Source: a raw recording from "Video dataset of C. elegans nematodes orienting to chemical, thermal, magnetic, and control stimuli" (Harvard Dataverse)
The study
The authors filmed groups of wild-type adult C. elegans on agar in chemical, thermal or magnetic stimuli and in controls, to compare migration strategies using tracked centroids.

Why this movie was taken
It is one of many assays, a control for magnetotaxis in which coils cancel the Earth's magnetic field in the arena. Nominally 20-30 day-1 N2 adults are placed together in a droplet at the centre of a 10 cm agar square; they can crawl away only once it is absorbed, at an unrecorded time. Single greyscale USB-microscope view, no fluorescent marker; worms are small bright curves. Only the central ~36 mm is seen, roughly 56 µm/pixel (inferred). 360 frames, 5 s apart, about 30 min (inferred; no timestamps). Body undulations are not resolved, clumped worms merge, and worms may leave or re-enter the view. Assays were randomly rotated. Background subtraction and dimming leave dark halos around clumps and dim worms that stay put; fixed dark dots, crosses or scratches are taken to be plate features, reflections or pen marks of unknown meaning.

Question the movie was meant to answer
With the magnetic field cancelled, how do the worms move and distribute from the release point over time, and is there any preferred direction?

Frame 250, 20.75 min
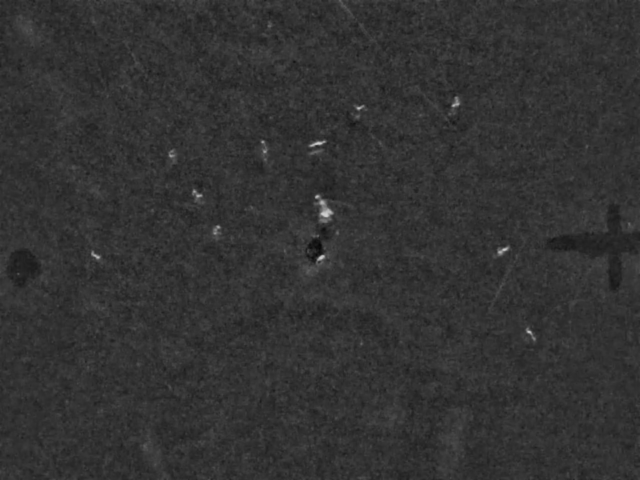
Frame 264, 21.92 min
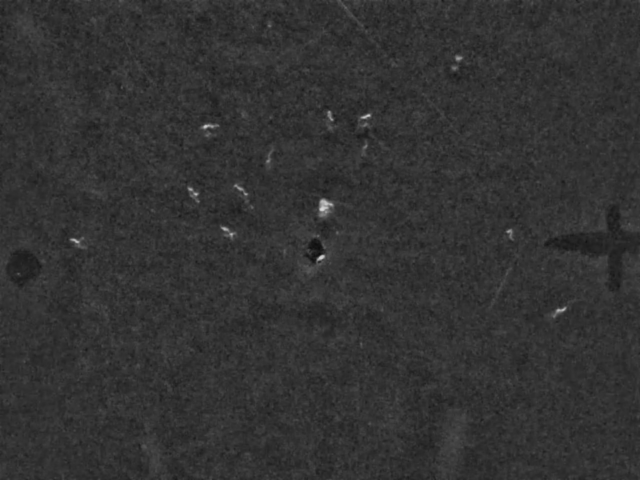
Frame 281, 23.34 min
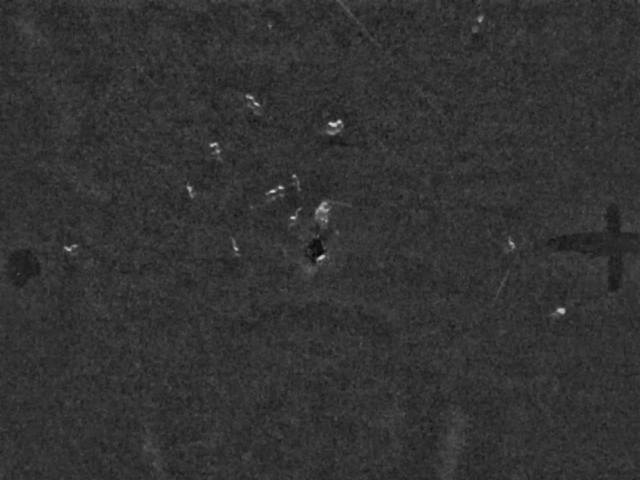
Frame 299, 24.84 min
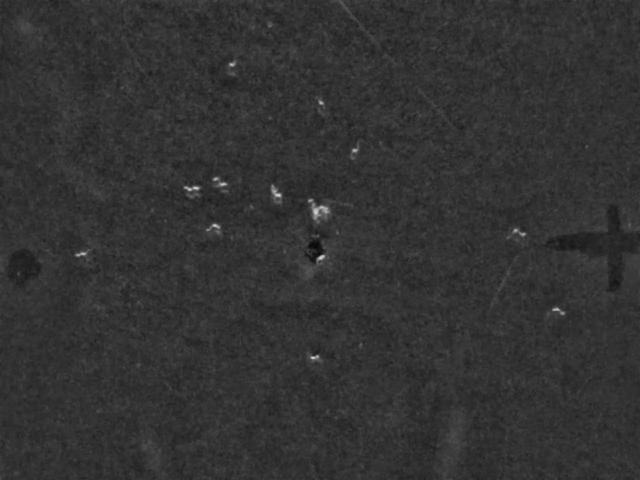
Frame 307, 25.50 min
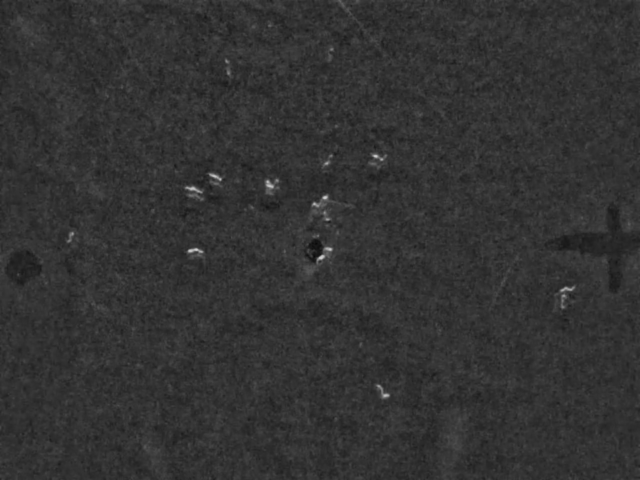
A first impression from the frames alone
Two worms about 5 mm apart stop, dip, run and stop almost in step for five minutes. On the sheets both worms barely move from about 19.6 to 20.75 min. Both shift down by roughly 1 mm by 21.34 min, both run up and right by roughly 2-3 mm by 21.92 min, and both then stay within about a millimetre until 24.84 min. Their spacing and relative bearing stay nearly constant. They are far too distant for touch, and the hooked body and plate marks do not shift, so plate or camera movement does not explain it. The notes report both worms' moves but not the synchrony. Isolated off-food worms should switch between runs, reversals and dwelling independently. A shared trigger such as vibration, an air current or a light change could align their transitions, and a shared local surface or odour gradient could align their headings. With many possible pairs, chance remains a serious alternative. The lockstep is not seen before 19.6 min and ends after 24.84 min, when one worm runs down about 4 mm.

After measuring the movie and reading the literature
Two worms' matching run is probably chance
Two worms about 5 mm apart really did pause, make one run and pause again at nearly the same times, and a third worm 20 mm away ran then too, but their headings differed, most other worms did not join in, and chance remains the likeliest reason.

Off food, C. elegans alternates runs, turns and pauses, treated as stochastic in uniform surroundings. The first reader saw two worms about 5 mm apart apparently doing this together for five minutes.

What is seen: one pair, in one movie, slowed together at about frame 229, became active at 253, ran, and stopped at 264-265. Speed correlation is 0.83-0.88 at about zero lag. Tracks have no gaps, fixed marks moved at most 0.2 px, and codec keyframes fall elsewhere. It is worm movement.

What does not hold is lockstep for five minutes. It is one run of about a minute between two pauses. Speed correlation is 0.08 in the later pause and 0.15 over the whole overlap. When both moved, headings agreed within 45 degrees in 2 of 9 steps. Spacing stayed near 5 mm because both mostly stayed put and their net displacements in the run were similar.

Evidence against chance comes first. This is the strongest of 56 pairs, with a best-window P of 0.007-0.13, about 0.03 at five minutes. On recheck a third worm 20 mm away correlated with both (0.65, 0.67), although it slowed later and did not stop with them; P is 0.018 as best of five others, and about 0.03 for any trio in the movie. The movie as a whole also shows shared speed changes above chance, but this depends on frames after 330, well after the episode.

Evidence for chance: among other worms outside the clump, only 0 of 6, 2 of 8 and 3 of 8 changed the same way at the three events, about as many as changed the opposite way (3, 2 and 2). Up to frame 330 the group shows no excess synchrony without the pair (P = 0.54). Runs matched at both ends number 3 against 2.9 expected. Nearby pairs are not more correlated than distant ones. The pair match is absent in both testable other movies; three could not be tested. Planted coupling was detected.

The small P values do not pay for freedom to notice any pattern, and they overlap. My judgement is chance, about 78%. A shared disturbance affecting two or three worms remains possible, whether plate-wide (10%) or local (10%). Its cause is untested: there is no vibration, air or light record, and flicker subtraction would hide a light step.

The record does not mention synchrony; the preprint could not be found. The nearest paper opened, PMC3818405, found no shared path direction between successive worms on a plate, and did not test simultaneous pausing.

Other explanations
1) Weak plate-wide trigger (vibration, light, coil change) to which only some worms respond: about 10%. For: the third worm, and the late group speed-up. Against: the counts at the three events (0 of 6, 2 of 8, 3 of 8), and the third worm's slowing is late. Flicker subtraction would hide a light step, and there is no sensor record.
2) Local trigger reaching only this pair (air, odour, surface film): about 10%. No third worm was near, so not excluded. Close pairs are no more correlated than distant ones (0.024 under 10 mm, 0.113 beyond), and the third worm is far away.
3) Communication or following: about 1%. Never closer than 3.7 mm, headings differ; untested otherwise.
4) Camera, plate, codec, averaging or identity artefact: about 1%. Fixed marks still, no gaps, keyframes at other times. Tracking smooths over about 1 frame and speed over 3-4 frames, which raises correlations; the shuffled controls carry the same smoothing.

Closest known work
PMC3818405 (passages opened), nearest: off-food worms on agar without stimuli. Same: heading memory of about a minute; paths of successive worms on one plate uncorrelated. Differs: no test of simultaneous pairs for shared pauses.
PMC5662291 (passages opened): navigation in isotropic settings treated as stochastic runs and turns. Differs: no pairwise timing.
PMC3750945 (passages opened): a tap to the plate makes worms reverse briefly. Same: a possible shared trigger. Differs: a deliberate, non-localised stimulus.
PMC5898909, PMC5898907, PMC4525075 (not opened; abstracts or openings): magnetic orientation, no pairwise synchrony mentioned.
Left as new: nothing established; no paper seen reports distant isolated worms pausing and running in step, but one episode does not show it either.

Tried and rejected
- Identity swap, plate shift, codec update: rejected.
- Five-minute lockstep and aligned headings: rejected.
- My earlier statement that no other worm joined was wrong: a third worm did in part.
- First 40-shuffle surrogate (none reached 0.87) made the match look stronger; 300 shuffles gave P about 0.03.
- Whole-movie group synchrony as support for the pair: not used; it falls to P 0.11-0.48 when frames after 330 are left out. With frames 224-284 removed it was still P = 0.011, so it does not come from this episode.
- Positive controls: a lagged noisy copy of B in place of A was found as top pair (0.84); a planted shared run in half the worms was detected (P < 0.001).
- Not runnable: accelerometer, air-flow or raw brightness checks; three of five other movies for pairs.

